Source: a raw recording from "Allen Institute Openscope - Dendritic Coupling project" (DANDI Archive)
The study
Awake head-fixed mice, free to run on a wheel, watch Gabor-patch sequences and natural movies, whose patterns are violated in later sessions. The collection was made to test whether coupling between apical dendrites and somata of pyramidal neurons depends on how well visual input matches predictions.

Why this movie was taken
One excerpt of many, not chosen for its content. Male mouse 635489 (Cux2-CreERT2;Camk2a-tTA;Ai93, 147 days), anteromedial visual area. Layer 2/3 pyramidal neurons express GCaMP6f (brighter when calcium rises with activity). Two-photon, two planes at once: left, nominal 59 µm, aimed at apical dendrites (may include upper somata); right, nominal 177 µm, aimed at cell bodies. A bright cell can ghost at the same spot in the other panel. Blank screen 0 to 9.8 s, then regular Gabor sequences without violations ('rotate' block; four 0.3 s images plus 0.3 s blank, every 1.5 s) to 50.2 s. Mean running speed about 1 cm/s from 15 to 27.5 s, otherwise about 0. Recorded at 9.5 Hz; 3 frames averaged, so about 0.32 s per frame, too coarse for fast timing. Motion-corrected and denoised by the authors; fixed contrast set separately per panel, gamma 0.7. No scale; possibly rotated or mirrored.

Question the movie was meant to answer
Which structures in each plane change brightness, when, and is there any relation to the stimulus, to running or between the planes?

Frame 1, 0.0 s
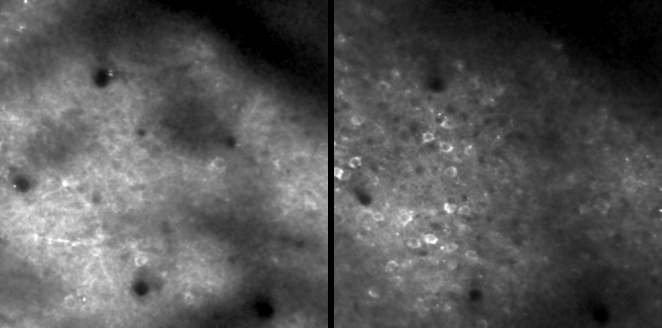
Layer 2/3 pyramidal neurons of the anteromedial visual area are being sampled at two depths. Their cell bodies collect input from basal dendrites and local circuits, while apical branches climbing toward the surface also receive long-range feedback, which may carry predictions. In such neurons, spikes and dendritic depolarization open calcium channels, and GCaMP6f reports the calcium that enters, with a decay lasting hundreds of milliseconds. The coming regular Gabor sequences will test whether cells and processes respond to expected input; nothing here violates expectation yet.

In the deeper plane, many somata appear as rings because the indicator fills cytoplasm but stays largely out of the nucleus. The shallow plane is mostly a dense felt of neuropil with a few thin, bright processes, probably dendrites, though axons of labelled cells could contribute. A few ring-like profiles there look like upper somata, so this plane is not purely dendritic. Penetrating vessels exclude indicator and leave dark holes at nearly matching places in both planes, confirming that the planes sample the same tissue column.

The mouse is still, facing a blank screen. Some somata outshine their neighbours, but one frame cannot separate ongoing activity from high resting calcium or stronger expression.

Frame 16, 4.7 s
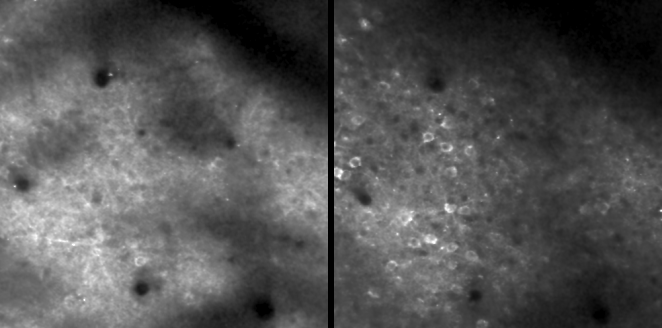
Individual layer 2/3 neurons fire sparsely and at different times, although the screen is blank and the mouse is still, so this activity needs neither a Gabor image nor running. In the deeper plane, a soma at the edge of the field flares at 1.6 s together with a thin process leaving it, then largely dims by 2.5 s. That is consistent with a short burst of spikes whose calcium signal reaches a proximal dendrite. A different cell nearby is bright at 4.7 s.

The shallow plane brightens at the matching spot during the first flare. Ghosting alone fits poorly: the shallow feature is a compact, slightly elongated spot, visible at rest and smaller than the soma, and it rises about 40% as much, whereas the neighbour at 4.7 s leaves only about 3%. A shallow process, perhaps this neuron's own apical dendrite, probably contributes, but it was not traced down to the soma. Elsewhere in that plane, an upper soma and a few processes that were bright at the start have faded, probably as earlier calcium was cleared.

Most of the conspicuous ringed somata hold steady, suggesting that high resting calcium or strong expression, rather than discrete bursts, makes them stand out.

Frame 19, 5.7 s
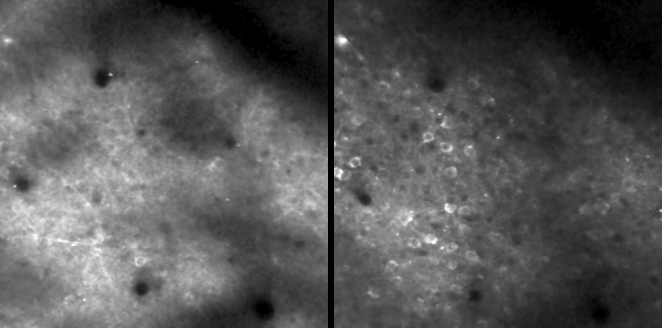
The edge neuron in the deeper plane, apparently the same cell that flared at 1.6 s, becomes active again, still with a blank screen and a still mouse. Its soma is only modestly bright through 5.0 s, starts to brighten at 5.4 s and is much brighter by 5.7 s. A single spike usually drives GCaMP6f to its peak within about 0.1 s, so a rise lasting across averaged frames suggests several spikes adding calcium faster than the cell clears it. The beaded process running away from the soma also grows clearer, probably because spikes spread into a dendrite and open calcium channels there.

The neighbour that was bright at 4.7 s is fading at 5.0 s and gone by 5.4 s, as the edge neuron starts to rise, so the two cells are active in turn rather than together. The shallow plane again brightens at the matching spot, in the same compact feature, where a shallow process and some crosstalk probably add together. The other prominent somata and the shallow neuropil show no comparable change, so this is one cell's activity, not a network-wide event.

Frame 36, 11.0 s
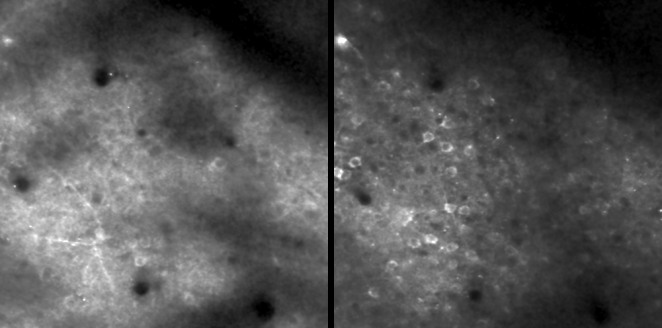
A branched neuron in the shallow plane undergoes a calcium event while the screen is still blank. Its processes are faint through 7.6 s, then by 8.2 s the junction and several radiating branches are bright together, and by 9.2 s they have largely dimmed. This geometry suggests an apical trunk dividing into its tuft, although a small upper soma at the junction remains possible. Spikes travelling back into the branches, or a dendritic calcium spike, could light them together; these frames cannot separate the two. No matching branched flare appears in the deeper plane, so ghosting is an unlikely source, and the parent soma is not identified.

The deep edge neuron follows its own course: it dims only partly by 6.3 s, climbs to a flare with its process at 7.6 s, fades until about 9.5 s, then rises again to peak near 10.7 s and is already easing at 11.0 s. This last rise starts close to the first Gabor sequence at 9.8 s, but the cell had flared three times on the blank screen, so one coincidence does not establish a visual response. The shallow branches stay near their pre-Gabor level, and most other somata hold steady.

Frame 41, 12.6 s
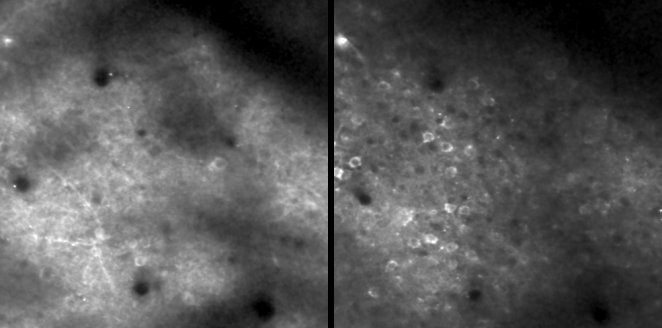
The regular Gabor sequences are now running, yet they recruit no obvious population response: most deep somata and the shallow neuropil stay close to their earlier brightness. Sparse firing is expected in layer 2/3, and weak or brief responses could be lost in the averaging.

The deep edge neuron remains the clearest active cell. Its soma and process dim until about 12.3 s, as calcium is probably pumped out and released by the indicator, then the soma brightens again by 12.6 s, suggesting renewed spiking. This renewal comes late in a sequence, before the next one at 12.8 s, and about 1.9 s after the previous peak near 10.7 s, so it does not repeat at the 1.5 s sequence period. The cell also flared on the blank screen, and nothing here ties it to a particular Gabor image.

The shallow branches hold nearly steady and remain traceable at 12.6 s. They do not clearly share the edge neuron's rebound, so these frames give no sign that the two structures are coupled.

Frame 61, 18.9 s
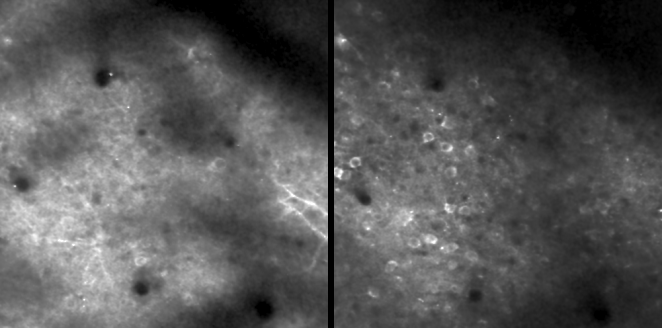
Different neurons take turns being active in the shallow plane. The first branched neuron flares again at 13.3 to 13.6 s, then fades to a faint remnant. A second set of dendrites, leaving the field at the opposite edge, is already clearer at 14.8 s, bright from 15.1 s and brightest near 16.7 s. GCaMP6f decays within hundreds of milliseconds, so four seconds of signal implies repeated or prolonged calcium entry, from spike trains or dendritic depolarization. A neighbouring parallel branch lights up sharply at 18.9 s, either a later-recruited branch of the same tree or another cell's dendrite. A separate short process near the margin of the labelled tissue flashes at 17.4 s. No similar structures appear in the deep plane, so these are unlikely to be ghosts, and their somata are out of view.

In the deep plane, a ringed soma near the large vessel fires two bursts: it flares at 15.5 s, is a ring again by 16.7 s and flares once more at 17.0 s. Its shallow counterpart is a faint copy of the same ring, as a ghost would be. The edge neuron peaks at 12.9 s, goes quiet, and stirs again by 18.6 s.

Running starts near 15 s, but the dendrites were brightening slightly earlier and most somata hold steady, so a locomotion effect is possible, not shown. Slight focus shifts could contribute.

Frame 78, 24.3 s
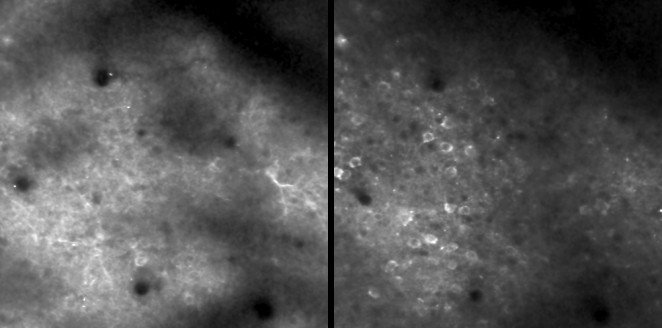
At least one dendritic tree in the shallow plane stays calcium-loaded, but its brightest part moves along the branches. The limb leaving the field flares at 19.9 s and dims by 20.8 s. A more interior segment then brightens steeply from 21.1 to 21.8 s, sags by 23.0 s and peaks again at 23.7 s, while the outer limb largely fades. Electrical signals cross a dendrite in milliseconds, so this is not a travelling spike. The two quick rises of the interior segment look like separate bouts of calcium entry, in that branch or in a neighbouring dendrite. The nearby upper soma also loses its ring over these seconds and a small dark profile sharpens beside the segment, so a depth shift in a running mouse probably alters what is in focus, but that drift is slower than the flares and cannot account for them alone.

The deep edge neuron fires again independently: its soma and process brighten from about 18.3 s, peak near 19.6 and 20.8 s and decline after 21.5 s. Its shallow counterpart rises with it. There is no clear relation to the Gabor sequence or running onset.

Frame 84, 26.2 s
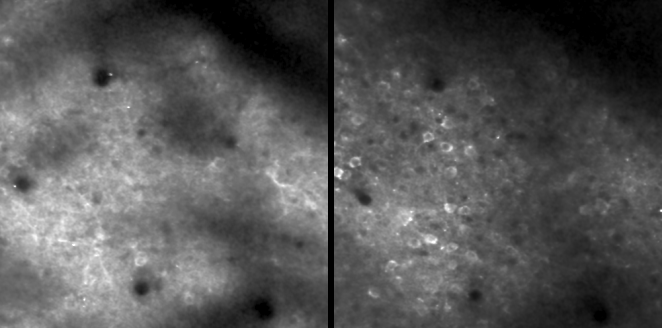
A different process in the shallow plane has a brief calcium transient while the long-active dendrite across the field winds down. The process, beside a vessel at the opposite edge, is faint at 24.3 s, brightens by 24.6 s, peaks near 24.9 s along a short oblique stretch and has mostly faded by 25.6 s. That is about what GCaMP6f would show after a short burst of spikes or a brief dendritic depolarization. The neighbouring vessel and fixed bright spots barely change, so refocusing is unlikely, and no matching flare appears in the deeper plane, so a ghost is unlikely too. The parent soma is not identified.

The interior dendritic segment fades more slowly and unevenly, with a brief rebound near 25.9 s, and remains traceable at 26.2 s, probably because calcium entry is tapering off in bouts. Running continues, so running alone does not sustain its signal. The deep edge neuron dims to one of its lowest levels, and its shallow counterpart follows, while most ringed somata hold steady. One transient near a sequence boundary, starting slightly before it at this time resolution, cannot establish a Gabor response.

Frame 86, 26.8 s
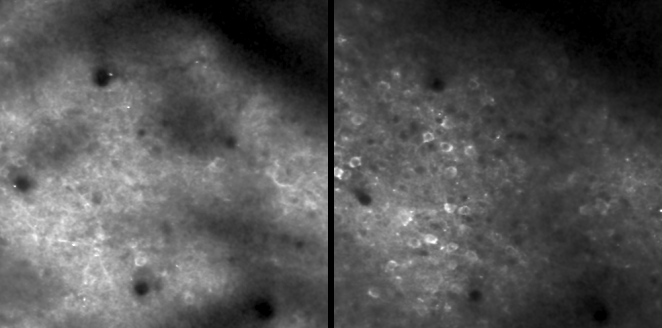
The long-active dendrite in the shallow plane continues to lose its calcium signal, probably because calcium entry has weakened and pumps are clearing what remains. From 26.2 to 26.8 s, its curved interior segment and the branches continuing toward the field edge dim together, although the curve is still traceable. A shared decline fits reduced spiking or depolarization of one tree better than separate inputs switching off branch by branch, but neighbouring dendrites could overlap here.

The small dark profile beside the segment, the nearby vessel and the fixed bright spots stay about as sharp as before. This step is therefore more likely a real calcium decline than a focus shift, unlike the ambiguous changes around 21 to 24 s.

A new Gabor sequence begins at about 26.3 s, yet neither plane shows an obvious population rise, and the prominent deep somata hold nearly steady. The dendrite was already fading while the mouse ran, so neither the sequence nor a change in running explains its decline.

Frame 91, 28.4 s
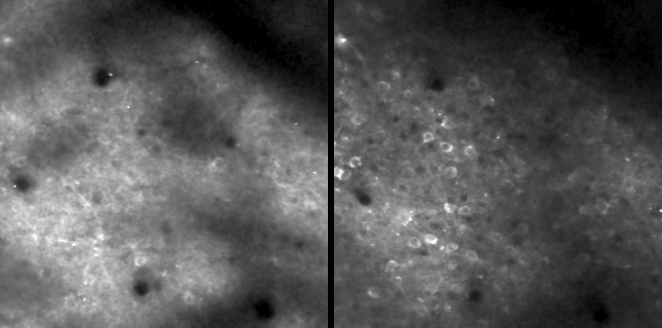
The deep edge neuron fires again just after the mouse stops running. Its soma stays dim through 27.8 s, brightens slightly by 28.1 s and strongly by 28.4 s, and the thin process leaving it grows clearer, as expected if several spikes add calcium in the soma and in a proximal dendrite. The shallow plane brightens at the matching spot, where a shallow process and crosstalk may both contribute. A Gabor sequence starts near 27.8 s and running ends near 27.5 s, but this cell also flared on the blank screen while the mouse was still, so neither is shown to drive it. Most other somata hold steady.

The long-active shallow dendrite fades further, leaving only a faint arc. Calcium clearance probably contributes, but a nearby point-like spot appears from about 27.5 s and another sharpens, suggesting a small depth shift as the mouse stops. The last part of this decline may therefore be partly loss of focus.

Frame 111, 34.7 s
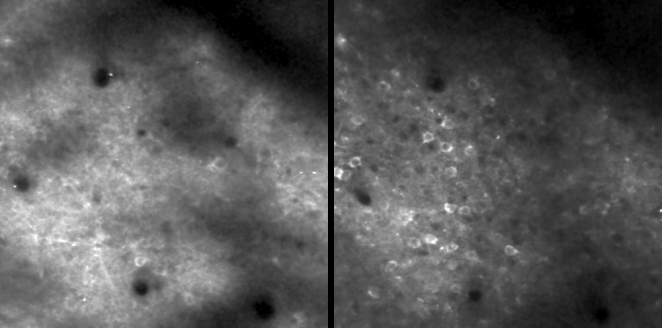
The deep edge neuron goes through its longest event yet, then falls quiet while the Gabors continue. Its soma and the beaded process leaving it are very bright from 29.0 s, the soma stays near that level to 30.3 s, and it is near its earlier level by 31.6 s. This probably reflects a longer spike train, with calcium entering the dendrite as well, followed by clearance. The neuropil of both planes rises slightly at 29.3 s, so some of the drive may be shared. The matching shallow spot rises and falls with the soma, and at the peak it takes on the soma's ring shape, so crosstalk now adds clearly to it. Later sequences bring no comparable flare, so this cell does not respond reliably to each repeat.

Other deep structures take their turn. A thin process passing a ringed soma near a vessel lights up at 30.6 to 30.9 s and is gone by 31.6 s; it could be a dendrite or an axon. A separate soma, inconspicuous before, turns solidly bright at 34.1 s and is a fading ring by 34.7 s, as after a brief spike burst. Above it, a small elongated shallow profile flashes at 34.1 to 34.4 s, perhaps its dendrite, perhaps partly a ghost. With the mouse still, running explains neither. Most somata hold steady, while a few shallow puncta appear or vanish, possibly through slight depth drift.

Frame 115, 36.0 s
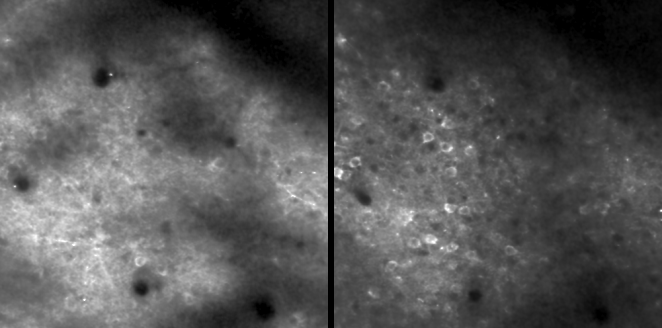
A dendritic limb in the shallow plane has a brief calcium event. It occupies the same oblique path near the field edge as the limb that was bright from 15 to 20 s, so the same dendrite is probably active again, this time with the mouse still. It is inconspicuous through 35.0 s, lights up along its length by 35.3 s, stays bright at 35.7 s and is dimming by 36.0 s. This rise and decay fit a short spike burst spreading back into the branches, or a local dendritic calcium spike. The fixed bright spots beside it barely change, arguing against refocusing, and there is no matching flare in the deeper plane to suggest a ghost. The parent soma is not identified, so coupling cannot be judged.

In the deeper plane, the soma that formed a bright ring at 34.7 s fades as its calcium is probably cleared, while a small structure among the central somata brightens around 35.0 to 35.3 s and dims by 36.0 s.

A Gabor sequence begins near 35.3 s, close to the branch event, but one coincidence does not show a response. The mouse is still, and most somata and the neuropil hold steady.

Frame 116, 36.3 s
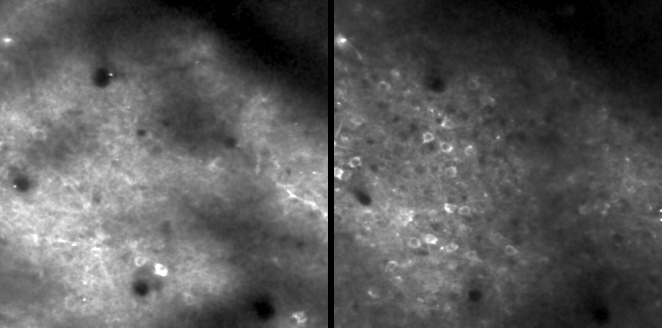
Several layer 2/3 neurons become active within the same 0.3 s, unlike the mostly one-at-a-time firing so far, and the surrounding neuropil rises with them. In the shallow plane, an upper soma beside a vessel goes from a faint outline to very bright, and a second ringed structure near the field edge, probably one or two somata, lights up too. Such a steep rise suggests a burst of spikes, with calcium entering faster than it is cleared. Under the vessel soma, small deep structures brighten slightly, more than other upper somata leave behind, so part of that deep signal may be real. The adjacent ringed soma and the vessels hold steady, arguing against refocusing.

The oblique shallow branches brighten again, so their dimming at 36.0 s was only a lull. The deep edge neuron and its process also begin to flare, as does the matching shallow spot.

The diffuse brightening, about 3% of the raw signal in both planes in one frame, is among the steepest so far, while vessels and unlabelled margins stay dark. It probably reflects calcium in many unresolved dendrites and axons, which favours input shared across the local network over chance overlap of a few cells. It comes late in the Gabor sequence with the mouse still; one coincidence cannot show locking.

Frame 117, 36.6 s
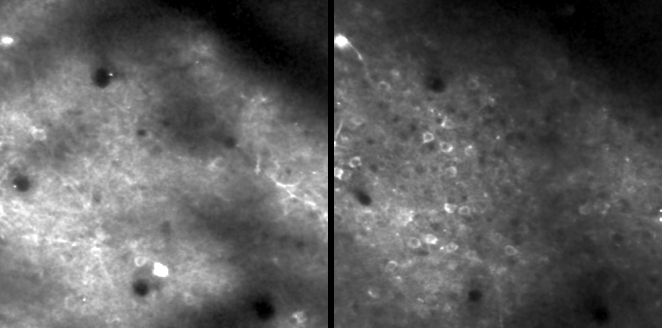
The cluster of activity is still building, and it now involves the tissue at large: the neuropil of both planes brightens further, a rise of about 4 to 6% of the raw signal since 36.0 s and, in the shallow plane, its highest level so far. Many fine dendrites and axons are probably loading calcium along with the visible cells, as expected from shared input.

The cells are not in step. The upper soma beside the vessel brightens further and its dark nuclear centre disappears, so calcium entry probably still outpaces clearance. Display saturation and out-of-focus light can fill the centre without indicator entering the nucleus. Beneath it, two small deep profiles brighten too; their shape does not copy the soma, so they may be processes rather than a pure ghost. The deep edge neuron rises even more, with its process clear well away from the soma, suggesting that spikes are loading the dendrite too; its shallow counterpart now takes on the soma's ring shape, so crosstalk contributes.

Another upper soma across the shallow plane brightens from a faint ring, with no matching deep flare, while the ringed structure near the opposite field edge already dims. The oblique branches stay bright, their curved inner segment joins them, and a steep limb nearby becomes clearer. Vessels and the adjacent ringed soma hold steady, arguing against refocusing. The staggered timing near the sequence's closing blank does not establish a Gabor response.

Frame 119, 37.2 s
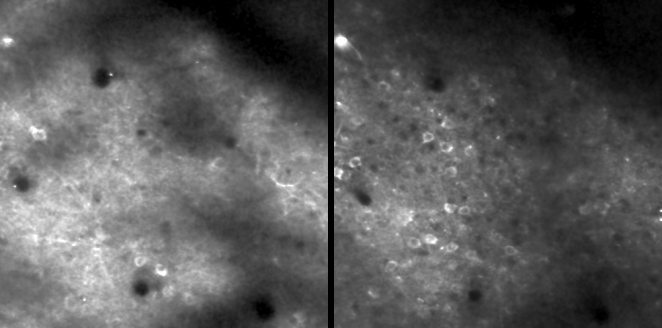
The burst of shared activity is ending: the neuropil is sinking back, and most participants lose calcium together although they were recruited at different moments. The upper soma beside the vessel shrinks from a solid bright profile to a crescent by 37.2 s, its dark nuclear centre reappearing. This supports display saturation or out-of-focus light, rather than indicator in the nucleus, as the reason the centre filled. Such a fast fall suggests its spike train stopped and clearance took over. The ringed structure near the field edge has faded to a dim ring. The outer oblique limb fades first, while the curved inner segment peaks near 36.9 s and outlasts it, the same order seen around 20 to 22 s. The mouse is still this time, so running-related focus shift is not needed; the two segments probably have different calcium time courses or belong to overlapping dendrites.

The deep edge neuron's process dims before its soma visibly does. Thin dendrites clear calcium faster for their volume, but the saturated soma could hide its own decline.

The upper soma across the shallow plane instead keeps brightening around a still-dark nucleus, suggesting continued spiking. A new Gabor sequence begins near 36.8 s, but this rise preceded it, and most other somata hold steady.

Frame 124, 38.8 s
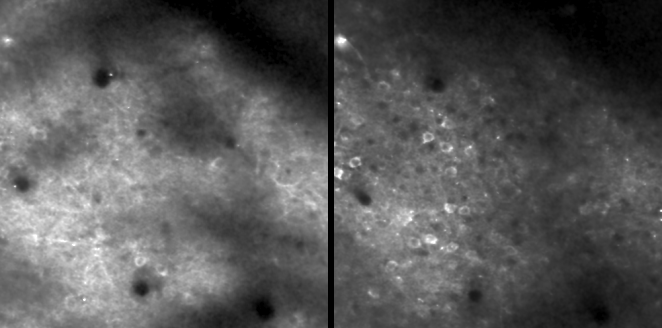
The shared burst is now over: the recruited upper neurons have probably stopped spiking, and clearance is returning their calcium toward earlier levels, with the neuropil back near its level before the burst. The last-recruited upper soma, across the shallow plane, dims sharply between 37.2 and 37.5 s and is only a faint ring by about 38.2 s. The crescent-shaped soma beside the vessel fades alongside it, although it peaked earlier. A steep drop followed by a slower tail fits GCaMP6f decay after spiking ends. The ringed structure near the field edge stirs once more near 37.6 s and then fades, and of the oblique branches only the inner curve remains faintly visible. The vessels, fixed bright spots and adjacent ringed soma stay sharp, so refocusing does not explain the loss.

The deep edge neuron declines later: its soma recovers slightly to about 38.2 s before it shrinks by 38.8 s, with its process still traceable. Renewed spiking probably prolonged its signal. The matching shallow spot follows it.

The upper somata fade during one Gabor sequence, and the next, near 38.3 s, evokes no comparable burst, which weakens a reliable link to each repeat. The mouse remains still.

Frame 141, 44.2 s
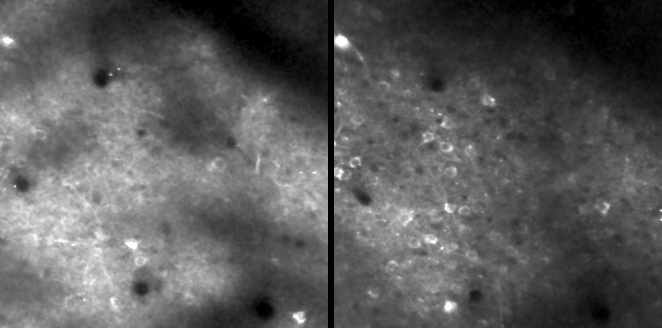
After several seconds with only individual flares, including two deep somata near 40.1 s, the layer 2/3 network enters a second cluster that reuses some of the same cells. The upper soma that leads it is not the vessel-side soma of the first cluster, which stays quiet; it lies on the other side of the steady ringed soma. It stirs by 42.3 s, is very bright at 42.9 to 43.2 s, dips and flares again at 43.9 s, suggesting at least two spike bursts. The deep edge neuron joins by 42.6 s and strengthens with its process.

The ringed structure near the shallow field's edge flares again at 43.9 s, and by 44.2 s a steep shallow limb that had lit at 36.6 s is bright, along with at least three deep somata, one near the lower vessel intensely. An elongated shallow profile above that soma brightens too; it does not copy the soma's shape, so it may be its dendrite, though crosstalk could add. Puncta appearing from 41.7 s hint at a slight depth shift, but cannot account for solid somata flaring in both planes.

The neuropil of both planes rises with them, less than at 36.6 s in the shallow plane. Repeated recruitment of the edge neuron, the edge ring and the steep limb makes shared input plausible. The first soma stirred before the 42.8 s sequence, intervening sequences evoked nothing comparable, and the mouse is still, so neither Gabors nor running is shown to explain it.

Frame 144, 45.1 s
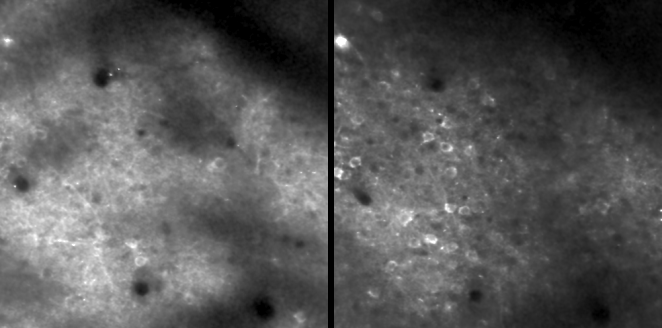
The second cluster of activity is ending: most of its neurons have probably stopped spiking within about half a second of each other, and clearance is now removing their calcium. The intense deep soma near the lower vessel falls steeply by 44.5 s and is nearly lost in its surroundings by 45.1 s. The ringed shallow structure near the field edge and the upper soma beside the steady ring also dim, fastest in the first 0.3 to 0.6 s. One deep soma fades from 44.2 s, while another peaks at 44.5 s before it dims. The steep shallow limb fades more gradually, and the neuropil sinks back in both planes. Vessels and steady somata stay sharp, so refocusing is unlikely.

The elongated shallow profile above the intense soma fades in step with it, as either its dendrite or a ghost would. The deep edge neuron, also brightest at 44.5 s, still looks saturated, but its process and its shallow counterpart dim. To the extent that crosstalk feeds that counterpart, it exposes a somatic decline hidden by saturation.

A Gabor sequence begins near 44.3 s, yet activity falls through most of it with the mouse still, which again argues against a reliable response to each sequence.

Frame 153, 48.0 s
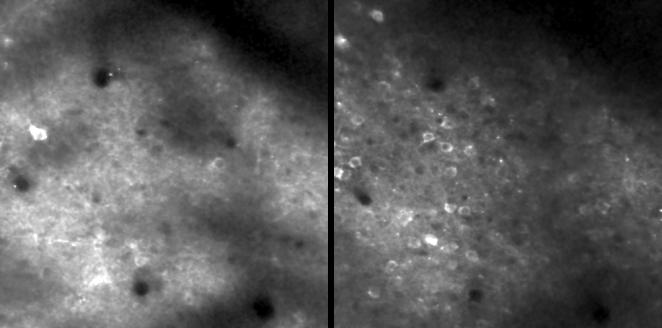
After about two seconds of quiet, two separate sites in the upper layer become active together by 48.0 s. One is the upper soma that was the last to join the burst at 37.2 s, now firing again: a faint broken ring through 47.3 s, it brightens at 47.6 s and turns almost solid by 48.0 s, with the same bulge beside its small dark centre as before, which could be a dendrite base or a second cell. That steep rise suggests a spike burst. To one side of the lower vessel, a patch of neuropil and a branching process brightens too, perhaps a dendrite loaded with calcium or out-of-focus signal from a cell just above or below. Neither has a matching deep flare, so ghosting is unlikely, and steady vessels and rings argue against refocusing.

In the deep plane, a soma at the far edge of the tissue fires slightly earlier: it peaks at 47.6 s and is already falling at 48.0 s. An already bright central soma rises modestly. The deep edge neuron has dimmed and lost its process by about 46.7 s and stays low, so it does not join this event.

The flares fall within the sequence starting near 47.3 s, but the one from 45.8 s evoked nothing similar. The mouse is still.

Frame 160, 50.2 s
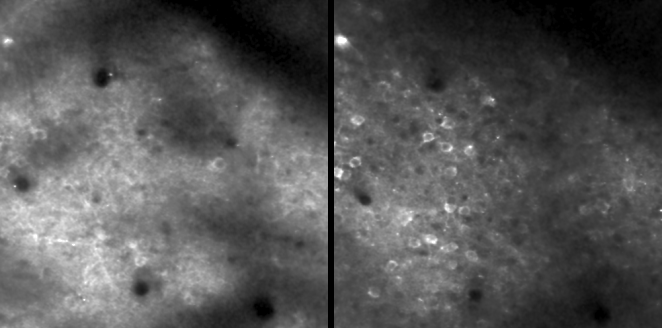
The paired upper-layer event ends quickly while individual deep neurons take over in turn. The upper soma shrinks at 48.3 s and is a faint ring by 48.6 s; the neuropil patch and branching process beside the lower vessel fade with it. This shared fall suggests that spiking or dendritic depolarization stopped at both sites and clearance took over. Steady neighbouring vessels argue against refocusing. The deep soma at the far tissue edge and the central soma also dim.

The deep edge neuron resumes firing by 48.6 s, peaks with its process near 48.9 s, dims, and is bright again at 50.2 s. A ringed central soma brightens from 48.6 s and peaks at 48.9 s, while the deep neuropil rises briefly. Another deep soma flares solidly at 48.9 to 49.2 s and largely fades by 49.5 s, fitting a brief spike burst. A compact shallow spot, much smaller than that soma, appears and vanishes above it; a pure ghost would copy the soma, so its ascending dendrite may contribute. Two further ringed somata brighten at 49.9 and 50.2 s.

The edge neuron's rise slightly precedes the sequence near 48.8 s and the mouse is still, so this excerpt ends without showing reliable Gabor or running responses. Dendrite-soma coupling is hinted at by such shallow spots but not established.

